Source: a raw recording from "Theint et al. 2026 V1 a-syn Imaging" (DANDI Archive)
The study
Lewy body dementias involve alpha-synuclein aggregates in cortical neurons and impaired visual perception. The authors inject primary visual cortex (V1) of Thy1-jRGECO1a mice with alpha-synuclein pre-formed fibrils, which seed aggregates, or a control solution, and image the awake mice through a cranial window over the following months.

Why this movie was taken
It is one of many recordings of spontaneous or visually evoked activity. This awake, head-fixed mouse faced a black screen 3 months after injection; the file does not say which injection it received. Two-photon imaging shows upper layers of V1. The red calcium indicator jRGECO1a brightens in neurons and their processes when they fire; it does not report aggregates. Left: fluorescence. Right: rise above each pixel's 30th percentile in this clip, black 0% to white +67%; faint flickering grain is photon noise. The clip is an excerpt of 600 of 3000 raw frames taken at 10 Hz, averaged in fours: 150 frames, 0.4 s apart, 0 to 59.6 s. Pixels are 1.1 µm. Frames are rigidly aligned; motion in depth and bleaching are uncorrected. The view may be rotated or mirrored.

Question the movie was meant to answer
What spontaneous activity do V1 neurons show without a visual stimulus, and where and when does it occur?

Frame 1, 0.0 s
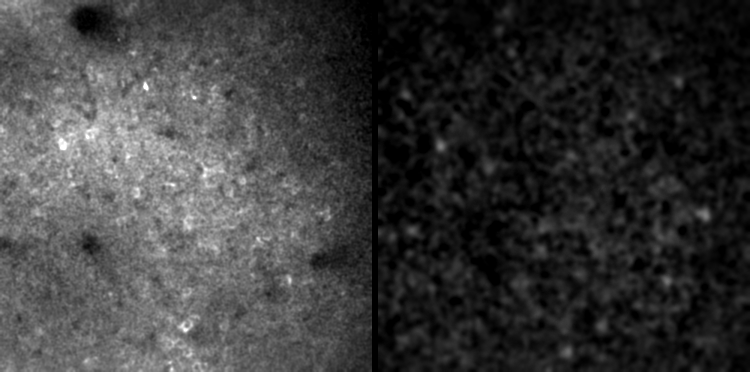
Upper-layer V1 of an awake mouse opens with few somata firing over a modestly raised background, and no large population event under way. In Thy1-jRGECO1a lines the indicator is carried mainly by glutamatergic pyramidal neurons [PMC6181368]. Their spikes open voltage-gated calcium channels, and jRGECO1a brightens within tens of milliseconds. Its half-decay in V1 of these lines was 110 to 180 ms under anaesthesia [PMC6181368], so each 0.4 s frame mostly reports firing in that frame or just before it rather than single spikes.

The diffuse glow is neuropil, the mesh of dendrites and axons. Scattered somata stand out from it, some as rings because the indicator is largely kept out of the nucleus. The round, unlabelled gaps are probably blood vessels. A few compact, very bright bodies show little rise, so their brightness probably reflects high expression, resting calcium or the lysosomal accumulation known for jRGECO1a [PMC6181368], rather than current firing.

With only a black screen in view, activity must come largely from recurrent cortical circuits, ongoing thalamic and long-range input, and arousal or movement signals. The recording asks which cells fire, and whether alone or together; alpha-synuclein seeding could alter this, but this animal's injection is unknown.

One of the brightest somata is itself raised by about 30%, so firing contributes to its brightness. The few other soma-sized spots are faint, and one frame cannot separate them securely from noise.

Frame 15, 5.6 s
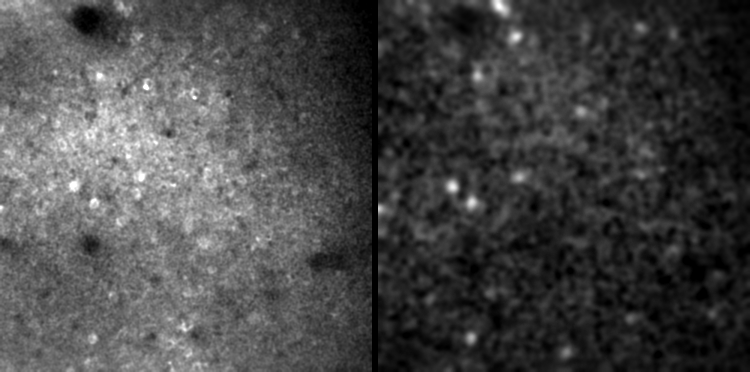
V1 has run through two episodes of shared firing separated by near silence, with a different handful of somata leading each time. The first lasts from 2.0 to 3.2 s: neuropil rises by about 10% across the field while many somata brighten. A neuron low in the tissue flares at 2.0 s, is still strongly raised at 2.8 s and is down by 3.2 to 3.6 s. Because the indicator decays faster than that plateau, the cell probably kept firing through it.

The field empties by 4.4 s, yet one left-side neuron fires strongly there and nearly alone. A lower-left neuron then bursts from 4.8 to 5.2 s. A neuron near the centre of the brighter tissue is active at 0.8 s, again at 2.4 s and again from 4.8 to 5.6 s, so some cells fire repeatedly.

By 5.6 s two neighbouring somata and several others brighten over broad neuropil glow as strong as in the first episode. Input shared across many processes is a plausible cause; in mouse V1, stimulus-independent neuropil activity is coherent over at least 200 µm [PMC5519560]. Some cell outlines also change, so motion in depth may add to the diffuse rise.

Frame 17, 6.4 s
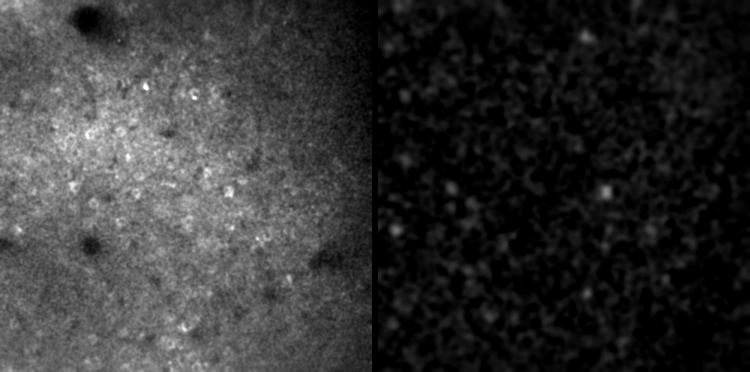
The brief rise in V1 activity ends over two frames: most leaders of 5.6 s are still firing at 6.0 s, a few other cells join them, and almost the whole field falls quiet by 6.4 s. The two neighbouring neurons stay raised by nearly 50% at 6.0 s and are only faint at 6.4 s. That decline fits firing that slowed or stopped, followed by calcium extrusion and indicator unbinding. The neuron near the centre of the brighter tissue was already near baseline by 6.0 s, so the group did not switch off in unison.

One soma right of the tissue's centre runs against the trend: it is weakly raised at 6.0 s and holds that level at 6.4 s, so it is now the strongest responder because its neighbours have stopped. Another near the left edge appears only at 6.4 s.

Neuropil glow drops broadly between 6.0 and 6.4 s, consistent with shared input or arousal withdrawing from many processes. A return from a depth shift could contribute, but resting cell outlines change little over this step.

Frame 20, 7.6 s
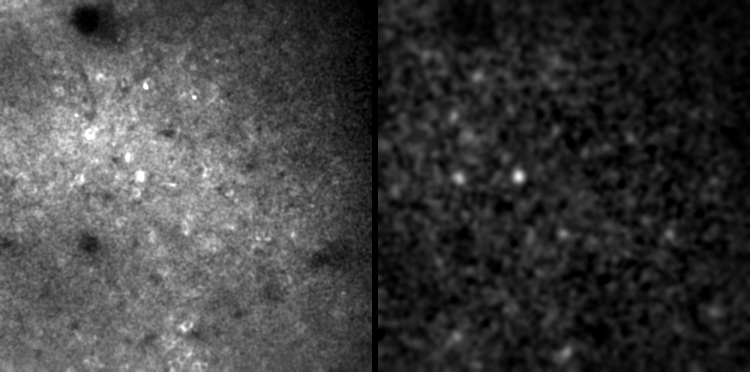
V1 passes through a lull of about a second, then starts another sparse episode with different leading cells. Firing fades cell by cell: the late-firing soma right of the tissue's centre is weak at 6.8 s and near baseline by 7.2 s, while the left-edge neuron stays raised through 6.8 s before fading. Its persistence makes a noise flicker unlikely.

Two faint somata appear in the upper left at 7.2 s. One remains weakly raised at 7.6 s, when two others, at rest 0.4 s earlier, become the strongest responders. Their steep onset fits short spike bursts driving calcium entry. The brighter is the neuron near the centre of the brighter tissue that fired at 0.8, 2.4 and 4.8 to 5.6 s, so this cell is drawn into successive episodes.

Neuropil also rises at 7.6 s, so these bursts probably ride on broader synaptic input or arousal, with only a few cells strongly recruited. A bright cell nearby changes outline, so a depth shift may add to the diffuse rise, but would less easily explain the two isolated strong responses.

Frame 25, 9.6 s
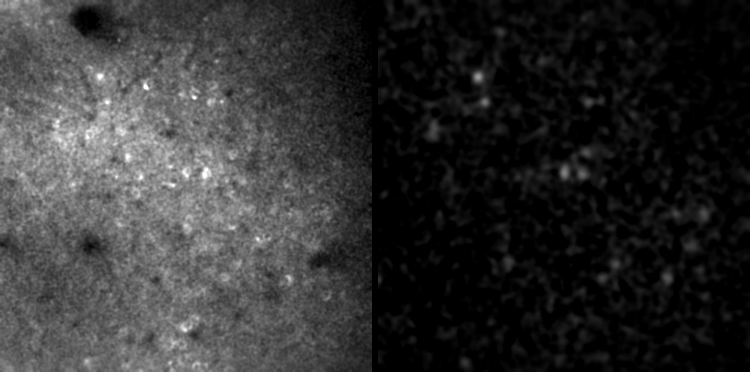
The episode that began at 7.6 s grows into the strongest field-wide rise so far, carried by a succession of small groups, each active for a fraction of a second. The left of the two leading cells brightens further at 8.0 s, joined by two cells below it, while the other leader dips. By 8.4 s that left group has weakened, the dipping neuron has recovered to about 50%, and three neighbouring neurons right of the tissue's centre, at rest at 8.0 s, flare together. One of the three dims by 8.8 s, but the other two stay intense. The strongest decays only through 9.2 and 9.6 s, so it probably fired for longer.

Close neighbours rising together suggests shared local input or recurrent excitation. The sequence alone does not show that one group drove the next.

Neuropil peaks at 8.4 s, nearly 14% above its resting level, then falls to a low at 9.6 s, probably as synaptic drive withdraws; a depth shift could contribute. Even so, an upper-left cell that was faint at 7.6 s is active again, with a neighbour below it, so sparse firing outlasts the diffuse rise.

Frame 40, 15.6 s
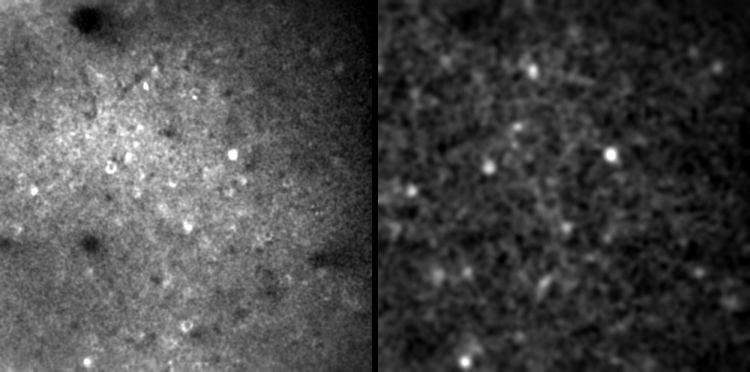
V1 falls into its deepest lull so far, then enters a broad rise nearly as strong as that at 8.4 s, with more scattered cells taking part. A left-side neuron fires strongly and nearly alone at 10.4 s; it is the cell that fired in quiet tissue at 4.4 s. After a one-frame neuropil rise at 11.2 s with few somatic responses, almost every soma and the neuropil are near or below baseline at 11.6 and 13.6 s, so shared synaptic drive has probably withdrawn. Yet the left-edge neuron bursts at 12.4 s and a cell in the upper-left corner flares at 12.8 s, showing that single neurons can still fire when the network is quiet.

One neuron right of centre fires at 14.0 s as neuropil recovers, a close neighbour takes over at 14.4 s, and by 15.6 s the neighbour has faded while the first fires again, more strongly. Scattered cells across the field are then raised over strong neuropil glow. Returning recurrent or arousal-related input could recruit them together.

Resting cell outlines and a vessel shadow also change at 15.6 s, so a depth shift may inflate the diffuse rise and bring some somata into focus.

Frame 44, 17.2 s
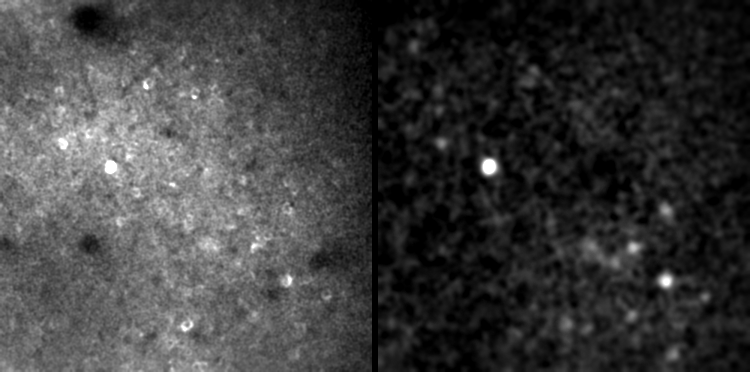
V1's broad rise breaks up into firing led by different cells, as field-wide neuropil declines unevenly and by 17.2 s is about half its peak. The strong responder right of centre at 15.6 s is only faint by 16.0 s, and the one near the lower edge is near baseline. Half-decays of 110 to 180 ms reported for Thy1-jRGECO1a in V1 [PMC6181368] can account for such steep drops if firing stopped soon after 15.6 s.

A left-edge neuron peaks at 16.0 s, then several scattered cells follow at 16.4 s. In the lower right, one neuron switches on at 16.4 s and stays active through 17.2 s. Two neighbours join it only briefly at 16.8 s, and another nearby cell rises as they fade. This turnover suggests locally shared input that recruits each cell differently.

The ring-shaped neuron left of centre is already strongly raised, by about 45 to 60%, from 15.6 to 16.8 s, then climbs past the top of the display range at 17.2 s, probably as its firing intensifies. Its centre fills in, probably from out-of-focus cytoplasmic light or display saturation.

Resting outlines stay altered through these frames, so the tissue has probably shifted in depth. A lasting shift may change which cells are in focus, but would less easily produce this rapid turnover among neighbours.

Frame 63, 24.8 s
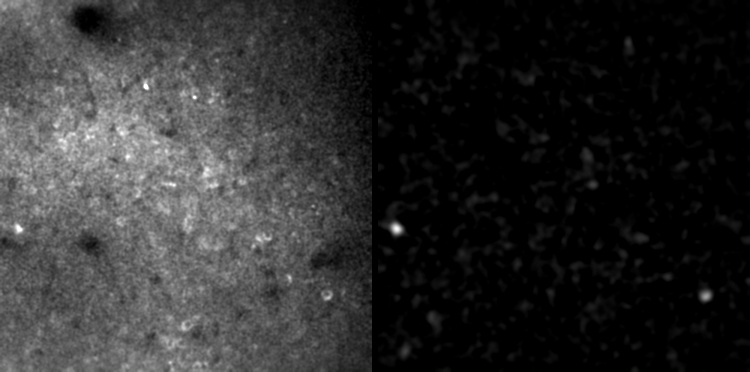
V1 alternates between near silence and loosely shared firing, recruiting different cells each time. The ring-shaped neuron keeps a high signal through 18.0 s, while its lower-right companion fades at 17.6 s. A right-side neuron bursts at 17.6 to 18.0 s although neuropil has already dropped. All three are quiet by 18.4 s, when nearly the whole field is at rest. At 19.6 s neuropil rises broadly, from 0 to about 10% within one frame, and scattered cells join, led by one right of centre and two upper neighbours, as expected if recurrent or arousal-related input reaches many cells but drives few strongly.

The field then quiets, though weak neuropil signal lingers toward the lower right at 20.8 s. The right-of-centre neuron fires again at 22.0 s and is weak at 22.4 s, with an upper-left cell. By 23.6 s a different set of mid-tissue neurons is active over a milder neuropil rise. Cell outlines hardly change at the 19.6 s onset, so that rise is difficult to attribute to a depth shift.

At 24.8 s V1 is quiet except for two distant neurons. The left-edge one has fired repeatedly, at 16.0, 19.6 and 22.8 s; the lower-right ring-shaped one was briefly active at 16.8 s. Both probably fire now without strong field-wide drive.

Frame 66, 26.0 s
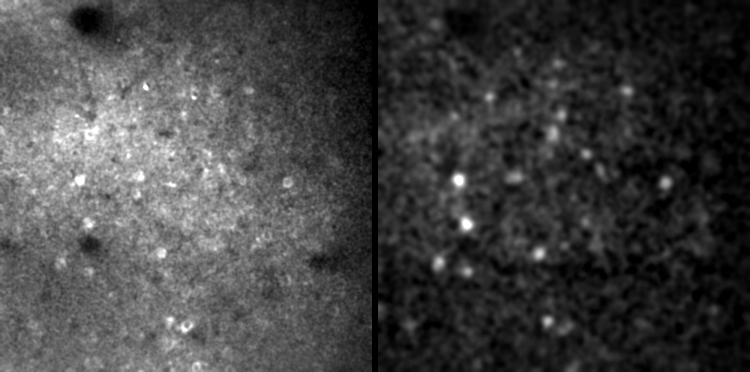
V1 turns from near silence into a broad, many-celled episode in just over a second, with individual cells leading before the field-wide rise. The two distant neurons of 24.8 s fade by 25.2 s, the left-edge one steeply, and three others replace them: the ring-shaped neuron left of centre that dominated at 17.2 s, a central one and one near the lower edge. The central neuron is already weak at 25.6 s, while the other two persist and neuropil begins to glow, mainly toward the upper left.

By 26.0 s the ring-shaped neuron has returned to rest, but about a dozen others are raised over stronger, wider neuropil. Of the two strongest, the lower was already weakly active at 25.6 s and builds up; the upper jumps from baseline. Growing recurrent or arousal-related input probably recruits cells at different latencies.

The lower-right neuron's outline also disappears, as expected if its firing ended and it sank into the brighter neuropil. Other rings sharpen at the same time, so a depth shift may add to some gains and losses.

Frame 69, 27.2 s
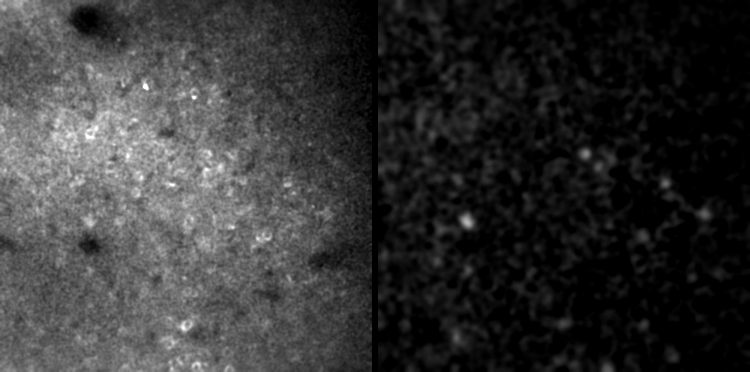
V1 sustains the broad episode for about another 0.8 s, while the leading cells change, and then falls sharply within 0.4 s. Of the two strong left-side neurons, the upper dims stepwise through 26.4 and 26.8 s but is still raised by about half, and reaches near baseline only at 27.2 s, so its firing probably tapered. The lower stays at or above the display limit through 26.8 s, so it probably kept firing. A neuron right of centre, moderately active at 26.0 s, surges at 26.4 s. At 26.8 s several right-side cells join over the strongest neuropil glow of this interval, so recruitment continues after the first group weakens.

By 27.2 s neuropil has dropped across the field. The lower-left leader keeps a moderate signal of about 45%, and the right-of-centre neuron and a few right-side cells are weak. Shared drive probably withdrew; with an indicator that halves in 110 to 180 ms in V1 [PMC6181368], these remainders are calcium clearing or the last spikes.

One right-side cell is raised at 26.0 s, weak at 26.4 s and strong at 26.8 s, which fits repeated firing. Its ring outline fades and returns too, so a depth shift may contribute there and to the final drop.

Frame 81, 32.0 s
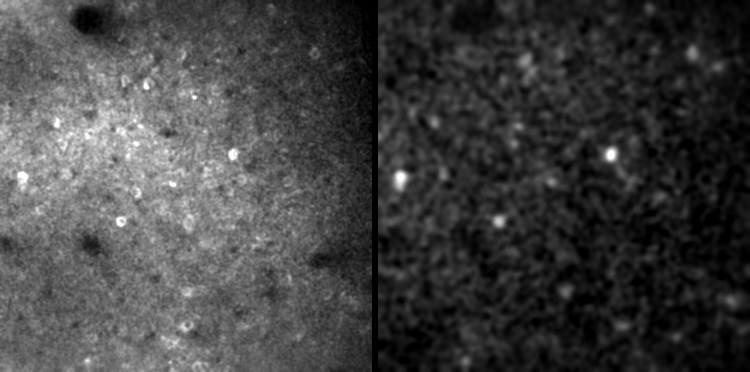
V1 keeps cycling between near silence and loosely shared firing, with rises and falls within about a second. At 28.0 s two distant neurons lead: an upper-left cell, and a right-side cell that was only faint at 27.2 s. Both are quiet by 28.4 s, as is nearly the whole field.

Neuropil then recovers at 29.6 s, and the right-of-centre neuron seen at 27.2 s flares again with a right-side pair. At 30.0 to 30.4 s more somata are active, several of them strongly and mostly right of centre, although neuropil is slightly lower, so cell recruitment does not simply follow the diffuse signal. Local recurrent excitation could explain this right-sided cluster.

After another lull, the left-side neuron that fired nearly alone at 4.4 and 10.4 s starts at 31.2 s and at 31.6 s reaches the display limit as neuropil rises with almost no other strong cell. At 32.0 s it has fallen by half, and three widely separated somata respond strongly over broader neuropil: one at the left edge, another ring-shaped one left of centre, and a close neighbour of the earlier right-of-centre cell. Shared input probably recruits them, but resting rings on the right also vanish as others sharpen, so a depth shift may enlarge this rise.

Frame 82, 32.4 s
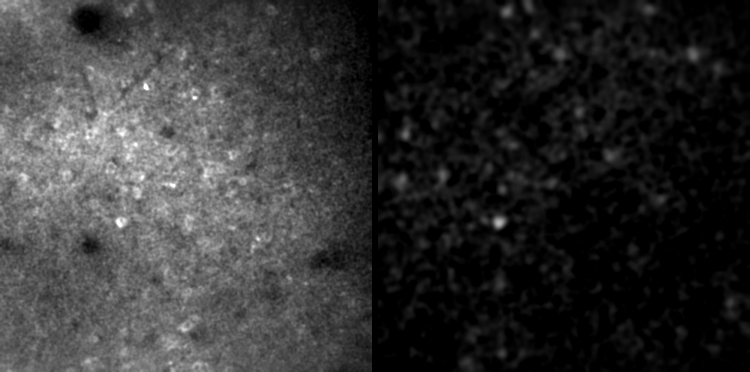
V1's broad rise collapses within 0.4 s, leaving one neuron as the clear leader. The ring-shaped neuron left of centre holds nearly the same signal as at 32.0 s, so it probably kept firing, while the left-edge and right-of-centre neurons that peaked with it fall to faint residues. The three cells were therefore recruited together but released separately, as expected if shared input starts the episode and each cell's own drive or inhibition sets how long it fires.

Neuropil also drops across the field, consistent with synaptic drive withdrawing from many processes. A few other somata stay weakly raised, including one in the upper right.

Calcium clearance can by itself explain the two steep falls, since Thy1-jRGECO1a signals in V1 halve in 110 to 180 ms [PMC6181368]. The tissue also moves, however: thin vessel-like shadows reappear in the upper left and several soma outlines change, so a depth shift probably exaggerates the collapse.

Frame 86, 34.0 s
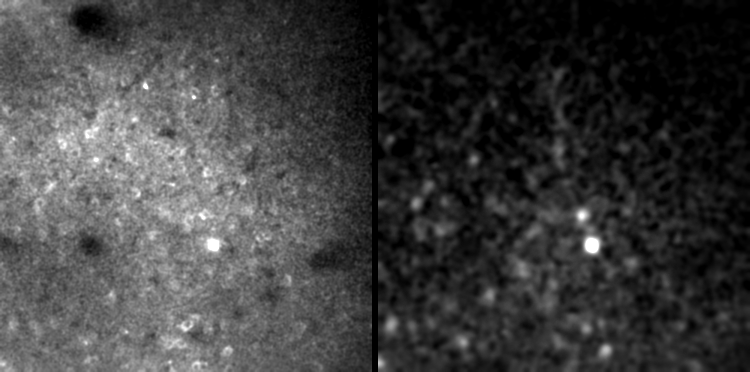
V1 passes from near silence into a new episode dominated by one intensely active neuron. The previous leader is back near baseline by 32.8 s, and almost the whole field stays quiet through 33.2 s, although several somata right of centre are already faintly raised. Two of these brighten sharply at 33.6 s, together with two right-side neurons that were at rest, so weak local firing may have grown into bursts as shared excitation increased.

The strongest neuron stays beyond the top of the display range at both 33.6 and 34.0 s, so it probably fires a prolonged burst while its three companions fade. Other cells have reached that ceiling earlier, so its true size cannot be ranked against theirs. A close neighbour above it, only faint at 33.6 s, is now strongly active. Their proximity allows local coupling, but common input fits equally well.

Neuropil glow first rises mainly around the leader, then spreads lower-left as scattered cells join. Ring outlines elsewhere sharpen at 33.6 s, so a depth shift may add to weaker changes, but hardly explains the leader's sustained surge.

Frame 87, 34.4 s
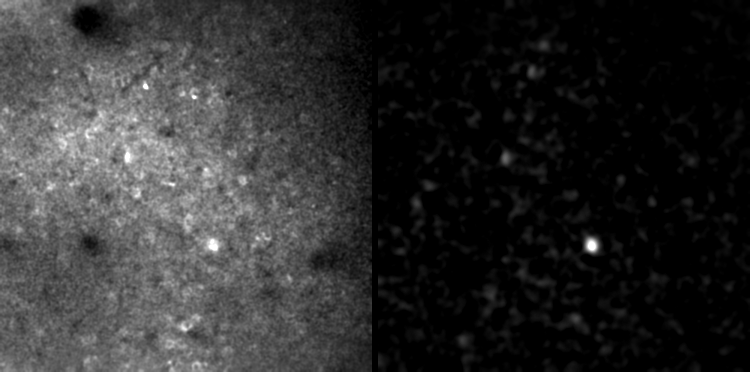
V1's shared episode collapses within 0.4 s, leaving the dominant neuron almost alone. Its signal stays very high, but the part at the top of the display range shrinks. With an indicator that halves in 110 to 180 ms in V1 [PMC6181368], so high a level suggests that the cell fired into this frame, probably more weakly, although slow clearance of a large calcium load would look similar. Its close neighbour above, strongly active at 34.0 s, is now near baseline, so the two cells shared an episode without sharing its duration. This argues against tight one-to-one coupling and suggests that each cell's own drive or inhibition limits its burst.

Neuropil glow and the scattered lower-left responders fade together, as expected if common synaptic input withdrew. One neuron left of centre goes against the trend with a modest new rise.

Thin vessel-like shadows are clear in the upper left, and the neighbour's outline vanishes. Resting tissue otherwise changes little from 34.0 s, so the neighbour's loss and the field-wide drop are better explained by firing that stopped than by a depth shift.

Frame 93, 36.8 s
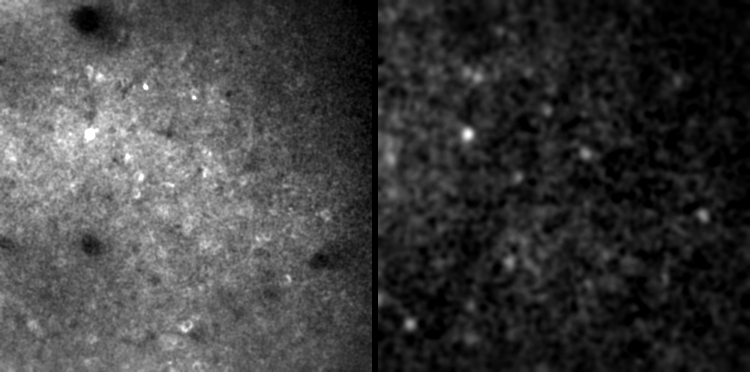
V1 completes one lull, the deepest so far, and starts another relay of small groups. At 34.8 s neuropil reaches its lowest level yet and the dominant neuron, at a moderate signal, is nearly the only cell still raised. It is a trace by 35.2 s. This stepwise decline is slower than the indicator's reported half-decay [PMC6181368], so its firing probably tapered or its calcium cleared slowly.

Neuropil returns across the field at 35.6 s, as an upper-left neuron jumps from rest to a strong response. It stays intense at 36.0 s while several nearby cells and one right of centre join, then fades by 36.4 s. The right-of-centre cell persists, and a far-right neuron fires briefly. A lower-left cell remains raised from 36.0 s onward. At 36.8 s a neuron below the first leader becomes the strongest, over neuropil glow that is greatest on the left.

Shared input probably opens the episode, with cells recruited at different latencies. Ring outlines and a right-side vessel shadow also change, so a depth shift may enlarge the diffuse rises, but less easily explains the two strong bursts.

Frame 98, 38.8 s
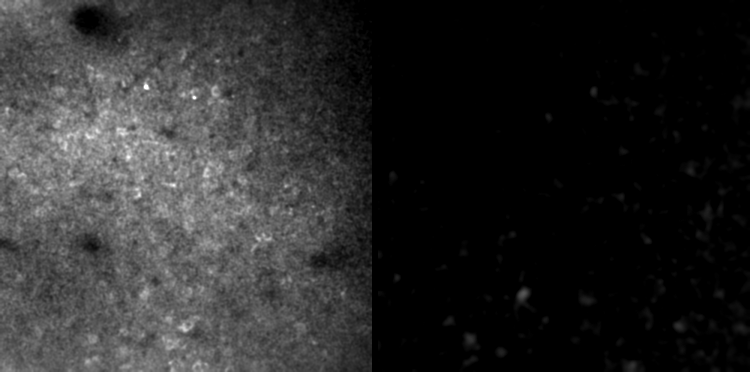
V1 relays firing through widely separated neurons for about another second, then drops into a field-wide lull. The upper-left leader stays intense through 37.2 s and has lost more than half its signal by 37.6 s, so it probably stopped firing soon after 37.2 s. A lower-right neuron flares only at 37.2 s. At 37.6 s the neuron below and right of centre that dominated at 34.0 s bursts again and leads, with the lower-left cell that fired at 4.8 s also active, and a left-edge neuron peaks at 38.0 s. These leaders are far apart, so shared input reaching cells at different latencies, or independent bursts, is more plausible than a wave spreading between neighbours.

Neuropil persists through 38.0 s, weakens at 38.4 s and is near or below baseline almost everywhere at 38.8 s, probably as common drive withdraws; cell outlines change little across this fall. One lower-centre soma, already faintly raised at 38.4 s, outlasts it. The 37.6 s leader looks broader and weaker at 38.0 s, so motion may exaggerate its decline.

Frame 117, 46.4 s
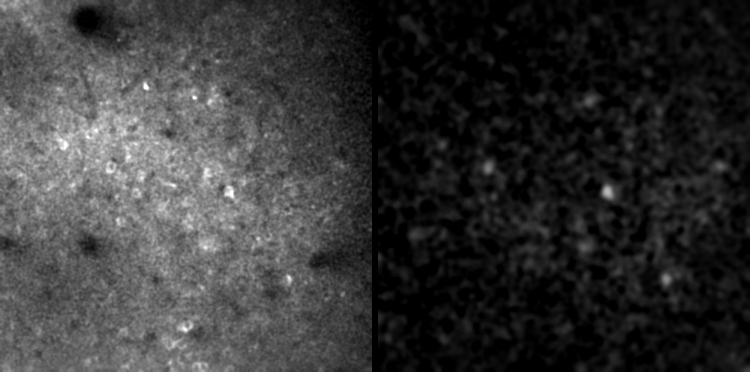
V1 keeps alternating between shared and isolated firing, and neuropil and somatic activity are only loosely matched. Two neurons respond weakly at 40.0 s, and a central neuron bursts almost alone at 40.4 s in quiet tissue. Neuropil then recovers mildly at 41.2 s with few clear somatic responses. Several somata follow at 41.6 s, led by a left-side cell, so rising input may precede strong firing by a fraction of a second. At 42.4 s the field is quiet except for one upper neuron. At 44.0 s a right-side cell fires; its ring was already in focus at 38.8 s without a rise, so refocusing alone hardly explains this response.

By 45.2 to 45.6 s several scattered neurons are raised together over stronger neuropil, suggesting shared recurrent or arousal-related drive. Most have faded by 46.4 s. The ring-shaped neuron left of centre is raised at 45.2 s, at rest at 46.0 s and raised again at 46.4 s, so it fires repeatedly rather than continuously. The right-of-centre cell that was weak at 40.0 s now leads, and another lower-right neuron joins. Small changes in cell outlines mean that a depth shift may add to the diffuse rises.

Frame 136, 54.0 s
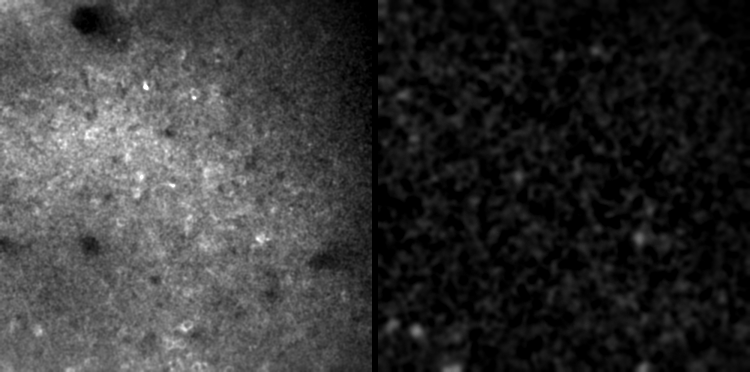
V1 moves through several brief episodes into near silence, then begins a weak recovery. The 46.4 s leader peaks at 46.8 s, when the rest of the field is nearly silent, so its burst does not need strong field-wide drive. At 47.6 s neuropil is raised broadly and a new set of scattered neurons is active, mostly in the left and central tissue. Shared input probably recruits them.

At 48.4 s this group gives way to one right-side neuron, the cell that fired at 44.0 s, which reaches the display limit at 48.8 s with only weak responses nearby. Its intensity and soma-sized confinement fit a strong burst better than a depth shift, and it is near baseline by 50.0 s. The ring-shaped neuron left of centre, quiet at 47.6 and 48.8 s, fires again at 50.0 s together with one right-side cell while neuropil is at a low, supporting repeated firing.

A further shared episode recruits scattered cells and neuropil at 52.0 s, and almost the whole field is silent by 52.8 s. Two neurons fire at 53.6 s. At 54.0 s neuropil recovers slightly, with lower-left neurons and the immediate neighbour of the 48.8 s leader. Several rings clear at 52.8 s are lost by 54.0 s, so a depth shift may contribute to this faint recovery.

